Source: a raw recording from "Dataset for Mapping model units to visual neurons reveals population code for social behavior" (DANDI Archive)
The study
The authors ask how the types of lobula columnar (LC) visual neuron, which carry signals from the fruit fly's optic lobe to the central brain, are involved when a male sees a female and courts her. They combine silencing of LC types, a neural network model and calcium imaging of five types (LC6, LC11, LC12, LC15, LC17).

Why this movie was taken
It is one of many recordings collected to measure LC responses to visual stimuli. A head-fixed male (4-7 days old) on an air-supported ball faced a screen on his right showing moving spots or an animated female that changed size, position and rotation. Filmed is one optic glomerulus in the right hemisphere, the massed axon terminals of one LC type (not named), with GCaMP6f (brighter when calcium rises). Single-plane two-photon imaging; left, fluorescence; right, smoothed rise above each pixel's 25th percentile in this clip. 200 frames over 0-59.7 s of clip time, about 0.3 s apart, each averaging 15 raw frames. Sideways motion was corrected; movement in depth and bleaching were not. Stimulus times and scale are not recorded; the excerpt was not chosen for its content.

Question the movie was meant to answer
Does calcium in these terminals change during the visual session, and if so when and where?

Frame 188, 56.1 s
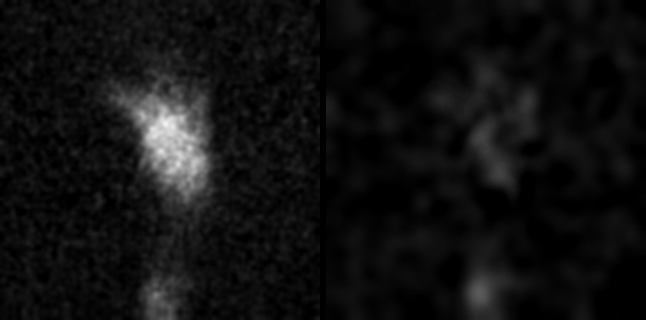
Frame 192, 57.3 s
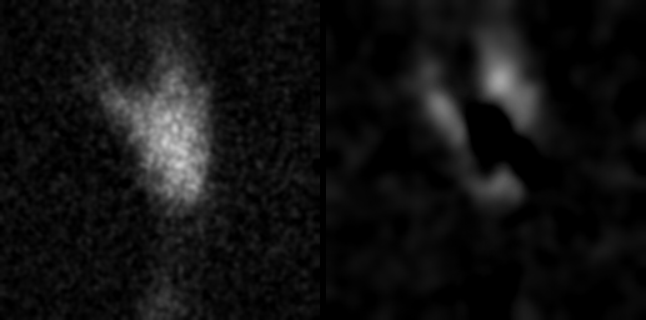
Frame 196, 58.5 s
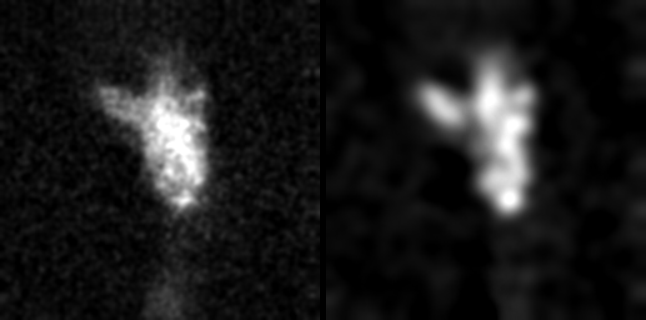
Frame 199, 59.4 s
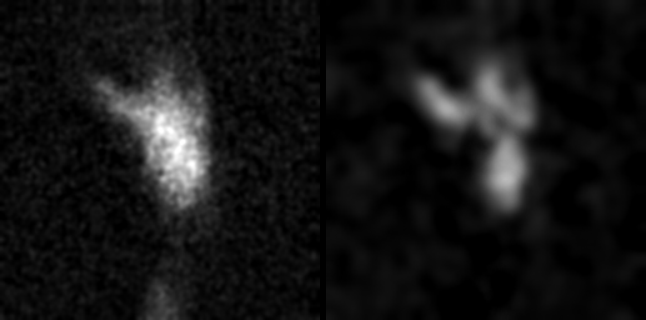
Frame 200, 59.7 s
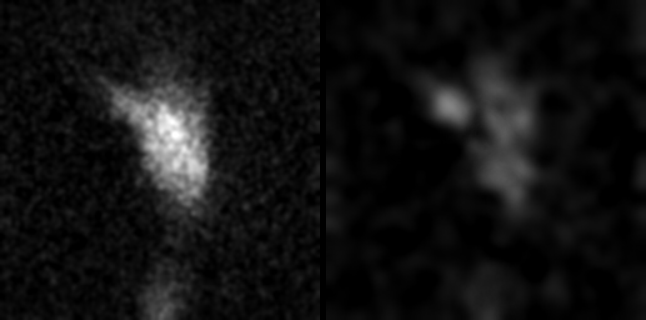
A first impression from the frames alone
One brief, probably population-wide calcium transient after about 58 s without a comparable event. Frames: at 58.5 s the core goes from below baseline to its strongest rise while tissue outside the labelled neurites stays dark. The rise peaks near 58.8 s and has mostly cleared by 59.4-59.7 s. No earlier position of the tissue brightened core and edges together. Established: synchronous spiking opens terminal calcium channels, and GCaMP6f can rise and decay this fast. Inference: many axons of this LC type fired together once. The long preceding quiet could mean a selective cell type, state-dependent gating, or no effective stimulus. The event does not itself show that it was visual.

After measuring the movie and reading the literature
One brief glomerulus-wide calcium rise, probably ordinary
Once in this minute-long clip, in its last second and a half, most of a cluster of a male fly's visual nerve endings brightened together by about a third and faded, which looks like an ordinary calcium response of these cells although what triggered it cannot be read from the movie.

Untested first: this file has no stimulus log, ball record, red marker or cell-type name, so the cause of the event cannot be tested here.

What is seen is one event in one clip of one fly. The core of the glomerulus went from 9% below its median at 58.2 s to 32% above it one frame later, peaked at 34% at 58.8 s, and was at 7% at 59.7 s, where the clip stops. No other peak exceeded 15%.

The brain moved in depth throughout, and a bout began at 57.3 s, so focus is the first suspect. A regression on depth state leaves residuals of 10-21 sd in four regions. Frames of matched shape carry less light by a factor of 1.33-1.38, and only frames 196-199 of 200 stand out. Ten earlier depth jumps raised the core by at most 6%. Unlabelled background and a side structure did not change. A fast rise decaying over about a second suits GCaMP6f (established knowledge). Calcium is therefore the best reading, short of a red-marker control.

The rise was broad: 24 of 29 tiles exceeded 2 sd. Five, in the upper margin and branch tip, did not; the upper margin had already brightened with the depth shift, so the right panel overstates the extent. How many axons fired, and whether together, is untested.

By the same matched test, 3 of 5 other movies contain comparable rises. Two accompany dimming of the whole field, which I infer is screen light lost to a large black spot, since the Methods list looming and expanding spots. The third, 16055781, stands alone like this one, but its depth match is weaker. This clip's own two dimmings gave no visible rise, although clipping could hide a small one, and the background was steady at 58.5 s. The trigger was not a screen-filling dark object; a small spot or the animated female remains possible.

Averaging 15 raw frames limits timing to 0.3 s but could not create the rise; excerpting cuts off its end.

The nearest paper is the source itself, PMC11136655, which reports such glomerulus responses as stimulus-aligned averages; PMC5293491 reports them for LC6, LC11 and LC16, and PMC9651947 their trial-to-trial variability and suppression while walking. Nothing of substance is left as new. I put an ordinary evoked response at about 65%. Movement-linked activation is not excluded, but 0 of 10 earlier bouts supports it, and 43% of earlier frames lie near a bout anyway. The quiet before the event cannot be read as selectivity or gating.

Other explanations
1. Depth movement. FOR: a strong shape change begins at 57.3 s, 1.2 s earlier, and it does account for the upper margin. AGAINST: two matched or regression tests, 0 of 10 earlier jumps. About 5%; a depth never visited earlier and containing brighter tissue cannot be excluded without a red marker.
2. Laser, detector or screen-light step. AGAINST: background and side blob unchanged, tile dF/F ranges 0.05-0.60, decay over 1 s. Pure gain is poorly tested by a near-zero background. About 2%.
3. Movement- or state-linked activation. FOR: it follows a depth bout by 1.2 s; in 16055781 a shape change also precedes the rise. AGAINST: 0 of 10 earlier bouts; 43% of earlier frames lie within 2.4 s of a bout, so coincidence says little; published walking effects on small-object LC types are suppressive. Depth motion is only a proxy for walking. About 14%.
4. Spontaneous synchronous event. No evidence for it; one search found no adult LC precedent. About 9%.
Remaining probability (about 5%) is an unlisted cause. Reasons for the quiet 58 s (selectivity, gating, ineffective stimuli) cannot be separated.

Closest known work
Nearest: PMC11136655 (source; relevant passages and imaging Methods opened): same recordings and measure, glomerulus-summed calcium responses to spots and fictive females; differs in averaging stimulus-aligned repeats. Nothing of substance is left as new except one unaligned example.
PMC5293491 (passages opened): two-photon calcium responses in LC6, LC16 and LC11 axon glomeruli to looming or small objects; overlapping terminals. Differs in known type and stimulus.
PMC9651947 (passages opened): large trial-to-trial variation of glomerulus responses, suppression while walking, red-channel control. Differs in having stimulus times, ball tracking and a red marker.
PMC7744102 (passages opened): LC6 looming responses, little obvious retinotopy in the glomerulus, consistent with a local stimulus brightening much of it.

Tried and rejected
Explaining the rise by depth state: failed by regression and by matched frames. A 10 s repeat in background light that would reveal a fictive-female block: autocorrelation 0.0-0.1, no known positive case, so it says little. A background change at 58.5 s: none, while the same measure finds the dimming epochs.
Limits: in dimming epochs the display floor is clipped (100% of far pixels in the darkest frame), so a small response at 7-9 or 13-15 s cannot be excluded, and corrected peaks there are distorted; 16055763 at 6.0 s is +0.50 corrected but +0.26 uncorrected over a wider mask. Its frame 22, with normal background, still gives ratio 1.29.
Withdrawn: an earlier reading of 4 of 5 movies; the same test supports 3 of 5.
Processing: each frame averages 15 raw frames and is rigidly shifted; this blurs onset and can redistribute light within the panel but cannot raise the panel's summed light by 6 sd except by exchanging tissue with the edges. The excerpt ends 1.2 s after onset, so full decay and any following event are cut off. The right panel's 25th-percentile baseline mixes depth with calcium; I used the left panel.

